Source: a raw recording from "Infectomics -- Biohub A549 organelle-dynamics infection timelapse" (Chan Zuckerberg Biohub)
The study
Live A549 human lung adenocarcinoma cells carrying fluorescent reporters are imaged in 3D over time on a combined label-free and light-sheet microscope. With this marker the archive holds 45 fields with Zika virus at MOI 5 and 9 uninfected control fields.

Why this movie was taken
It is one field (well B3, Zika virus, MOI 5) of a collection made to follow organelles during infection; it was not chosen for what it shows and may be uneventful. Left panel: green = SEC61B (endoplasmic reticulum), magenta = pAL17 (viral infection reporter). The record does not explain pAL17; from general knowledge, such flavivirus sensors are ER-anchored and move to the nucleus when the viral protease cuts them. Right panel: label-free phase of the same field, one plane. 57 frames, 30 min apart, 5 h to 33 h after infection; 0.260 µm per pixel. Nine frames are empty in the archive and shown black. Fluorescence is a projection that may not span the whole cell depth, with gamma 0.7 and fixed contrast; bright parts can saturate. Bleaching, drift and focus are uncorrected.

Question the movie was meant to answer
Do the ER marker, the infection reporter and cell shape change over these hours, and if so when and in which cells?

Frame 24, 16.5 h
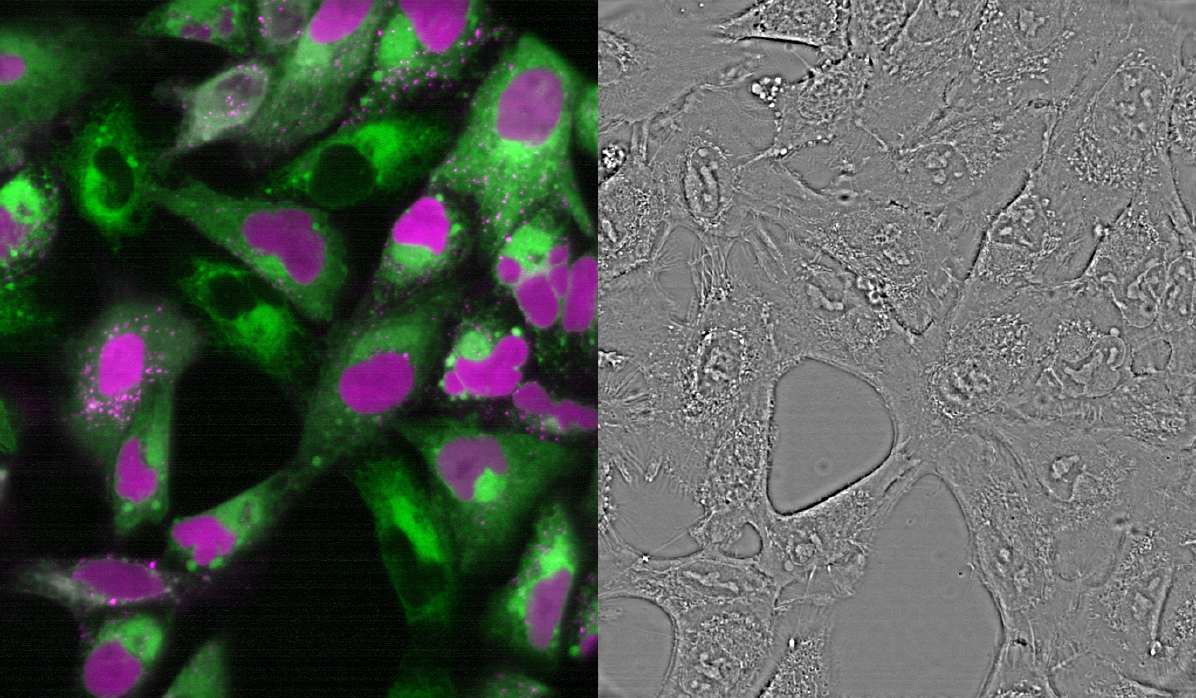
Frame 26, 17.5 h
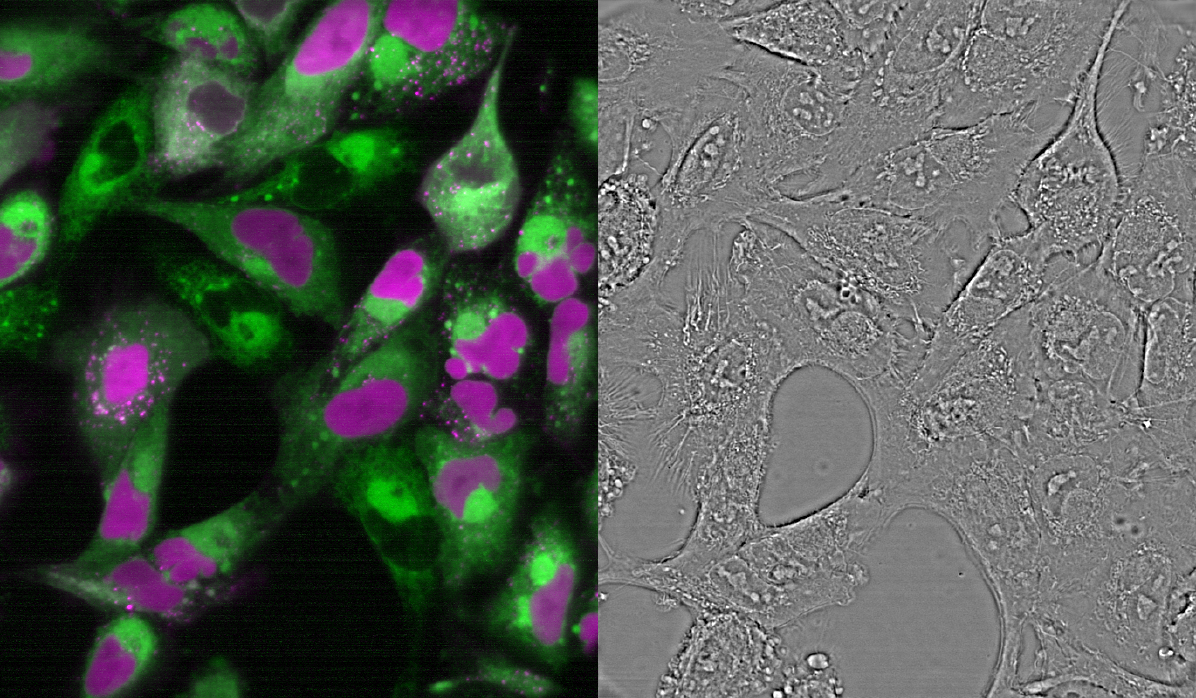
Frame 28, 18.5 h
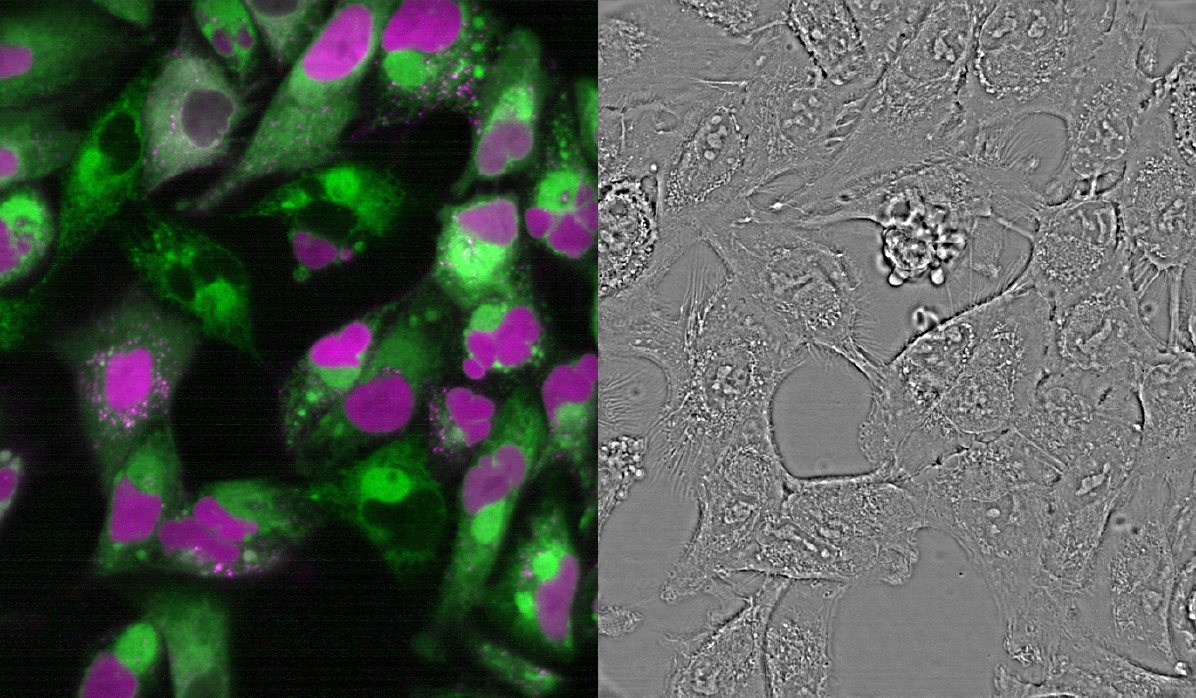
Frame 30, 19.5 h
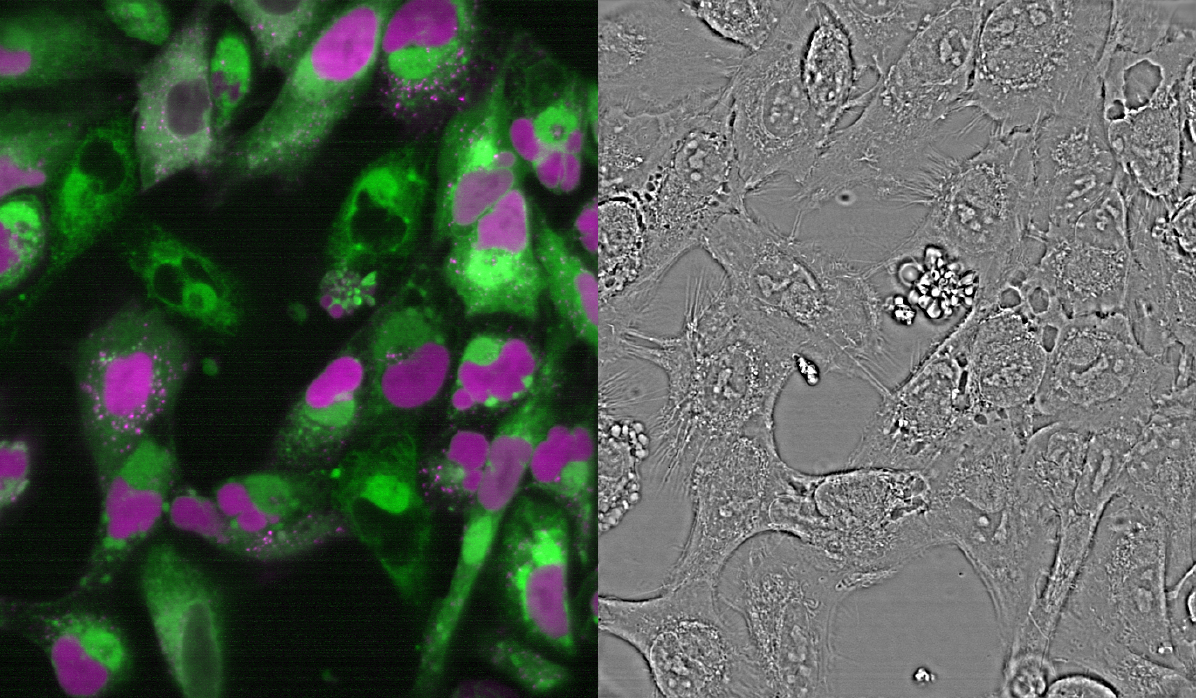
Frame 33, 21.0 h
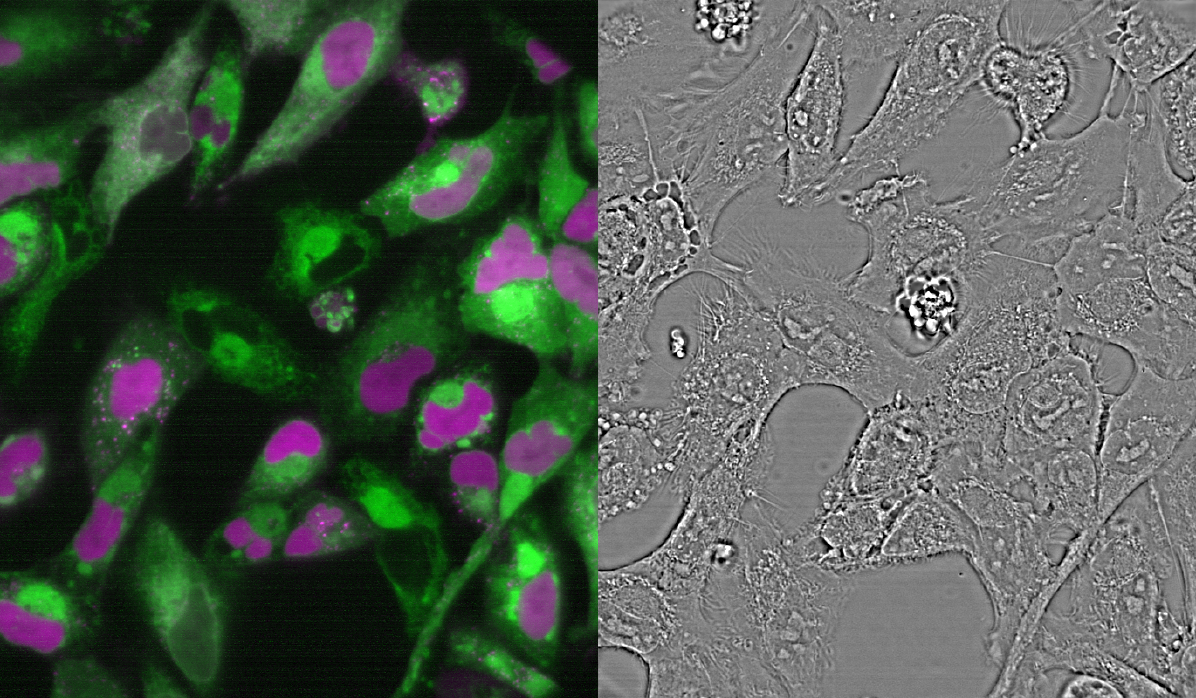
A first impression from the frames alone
One lineage divides with a dark nucleus, then admits pAL17 to the nucleus about nine hours later without rounding. Seen: a cell with mainly cytoplasmic pAL17 rounds at 16.0 h. A small cell with a weak nucleus respreads in its place by 17 h and appears continuous with the large cell whose nucleus overtakes its cytoplasm at 25.5-26 h and is clearly bright by 27.5 h. Most other nuclei shifted between 8 and 16.5 h. Inference: this cell is its own control, since envelope breakdown did not fill the nucleus but a later event without rounding did. The delay could mean second-round infection, slow replication or partial resistance. It has no obvious compact ER mass.

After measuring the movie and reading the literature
One infected-culture cell switches late after dividing
In a dish flooded with Zika virus, one cell divided while its infection sensor still read 'uninfected', and the one daughter followed throughout switched about 9 to 10 hours later without rounding up; why it was late cannot be told from the movie.

First, what could not be tested. No viral stain, cleavage-resistant sensor or spread block exists here, so the cause of the late switch is unknown. The evidence I first used for a second round, an empty interval in switch times, failed a direct check.

A549 cells with an ER marker and pAL17 were followed from 5 to 33 h after Zika virus. pAL17 is taken, from general knowledge, to sit on the ER until viral protease frees it to enter the nucleus.

The observation holds for one mother and one fully followed daughter. The mother divides at 16.0 h with a dark nucleus; phase shows the plate and two daughters. The daughter's nucleus-to-cytoplasm ratio is about 0.7 at 24.5 h, 1.25 at 25.5 h, 2.9 at 27.5 h and 7.6 at 33 h, in a flat, attached cell. Nucleus and cytoplasm change in opposite directions while the total is nearly level across the switch. The rise starts while a dark gap separates it from the bright neighbour. Some earlier ratios are noisy because of ring contamination. The sister is dark at 16.5-19.5 h and bright at 31 h, but unseen between.

The own-control argument is reasonable. In one control region 4 of 4 divisions leave dark nuclei, and the control median ratio stays 0.80-0.96. One already-bright neighbour rounds, spreads its signal and is bright again by the next frame. This is expected of a tethered versus freed sensor, not new.

Timing: 33 of 35 automatic switches in five infected fields fall at 7.5-15.5 h and 2 at 25-26.5 h. These were not checked one by one; 1 of 24 control tracks gave a false switch, and a visible A4 switch at 16.5-17 h was missed. So this cell is late, but neither a gap nor a second wave is shown. Four tracked dark nuclei remain dark at 30 h or later, including two daughters of a dark division in A3. Dead cells lie against the late cell, and the adjacent one breaks up an hour before the rise, so stress is a live rival. An ER patch after 28.5 h is weak support for infection; its score shows no trend.

Display: fluorescence is a projection with gamma, sampled every 30 min. Projection adds cytoplasm above and below the nucleus and softens ratios, but could not readily give a smooth opposite change over several hours; a change of cell thickness may contribute. Saturation is negligible.

No source paper exists. Nearest opened is PMC9640912: per-cell dengue reporter timing. What is left as new is one lineage, which is modest.

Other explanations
1) Slow, delayed or partly resisted first-round infection (about 39%). For: MOI 5 should reach most cells; switch times tail out (about 17, 25, 26.5 h); at least 4 tracked dark nuclei in infected fields remain dark at 30 h or later. Against: nothing direct.
2) Second-round infection (about 38%). For: timing after the main wave and after neighbours die. Against: no separate second wave is shown; the gap failed; no evidence of new entry.
3) Leak or nonspecific cleavage in a stressed cell (about 12%). For: dead-cell bodies lie on or beside the cell from about 23 h, and the adjacent cell breaks up at 24.0 h, 1 h before the rise starts. Against: the control shows no bulk change to 33 h, but its cells were not under such debris.
4) Transfer or fusion from the bright neighbour (about 4%). Against: the rise starts at 25-25.5 h with a dark gap in fluorescence, contact at about 26.5-27 h; total signal does not rise. Thin contacts below detection are not excluded.
5) Wrong lineage (about 4%). Against: plate to daughters to one continuous cell.
6) Projection, focus, saturation or bleaching (about 3%). Against: opposite, smooth change in the two compartments; negligible saturation.
Mitosis as cause of the delay: not supported, 0 of 2 daughters in A3 switched; the A3 late cell shows no division from frame 16 to its switch in frames viewed, but it enters at the edge at about frames 12-16 and an earlier division is not excluded.

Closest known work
Nearest opened: PMC9640912 (passages). ER-retained dengue reporter in U2OS cells enters the nucleus on infection, mock cells do not, half-maximum time per cell for 23 cells over 20 h. Same: sensor logic, per-cell timing, mock negative. Left as new: one Zika/A549 lineage that divides before a late switch; no wider claim.
PMC12336820 (passages): same reporter family; onset at about 8 or 12 h by cleavage sequence, half-maxima about 13 and 17 h. Same: first-wave timing is comparable. Differs: dengue, motif comparison, no lineage in the passages read.
Abstract excerpts only, not opened: PMC10627821 (picornavirus replication-rate heterogeneity); PMC6299096 and PMC6418128 (sister-cell similarity without infection); PMC11203561 and PMC7600424 (ER-to-nucleus protease sensors for other viruses).

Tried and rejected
Second-wave claim rejected: the tracker's 35 switches (33 at 7.5-15.5 h, 0 at 15.5-25 h, 2 at 25 h or later) missed a visible A4 switch at 16.5-17 h. A looser filter gave 39 switches (37/0/2) and missed it too, so absence in the tracker is not evidence.
Tracker false positives: 1 of 24 initially dark control tracks 'switched' (12.5 h) but fell back to 0.75 and its images show a nucleus no brighter than its cytoplasm beside bright neighbours; the looser filter adds a second at 20.5 h, not viewed. The 35 infected switches were not individually checked. 77 of 124 infected tracks start already bright and 12 never switch while tracked.
Frame-wide fraction of switched nuclei: unreliable, 10-31% of control objects exceed 1.2.
A3 daughters, disc at frame 14 gave 1.02 and 1.73; later values 0.60-0.92 and images show dark nuclei.
ER compactness score: uninformative.

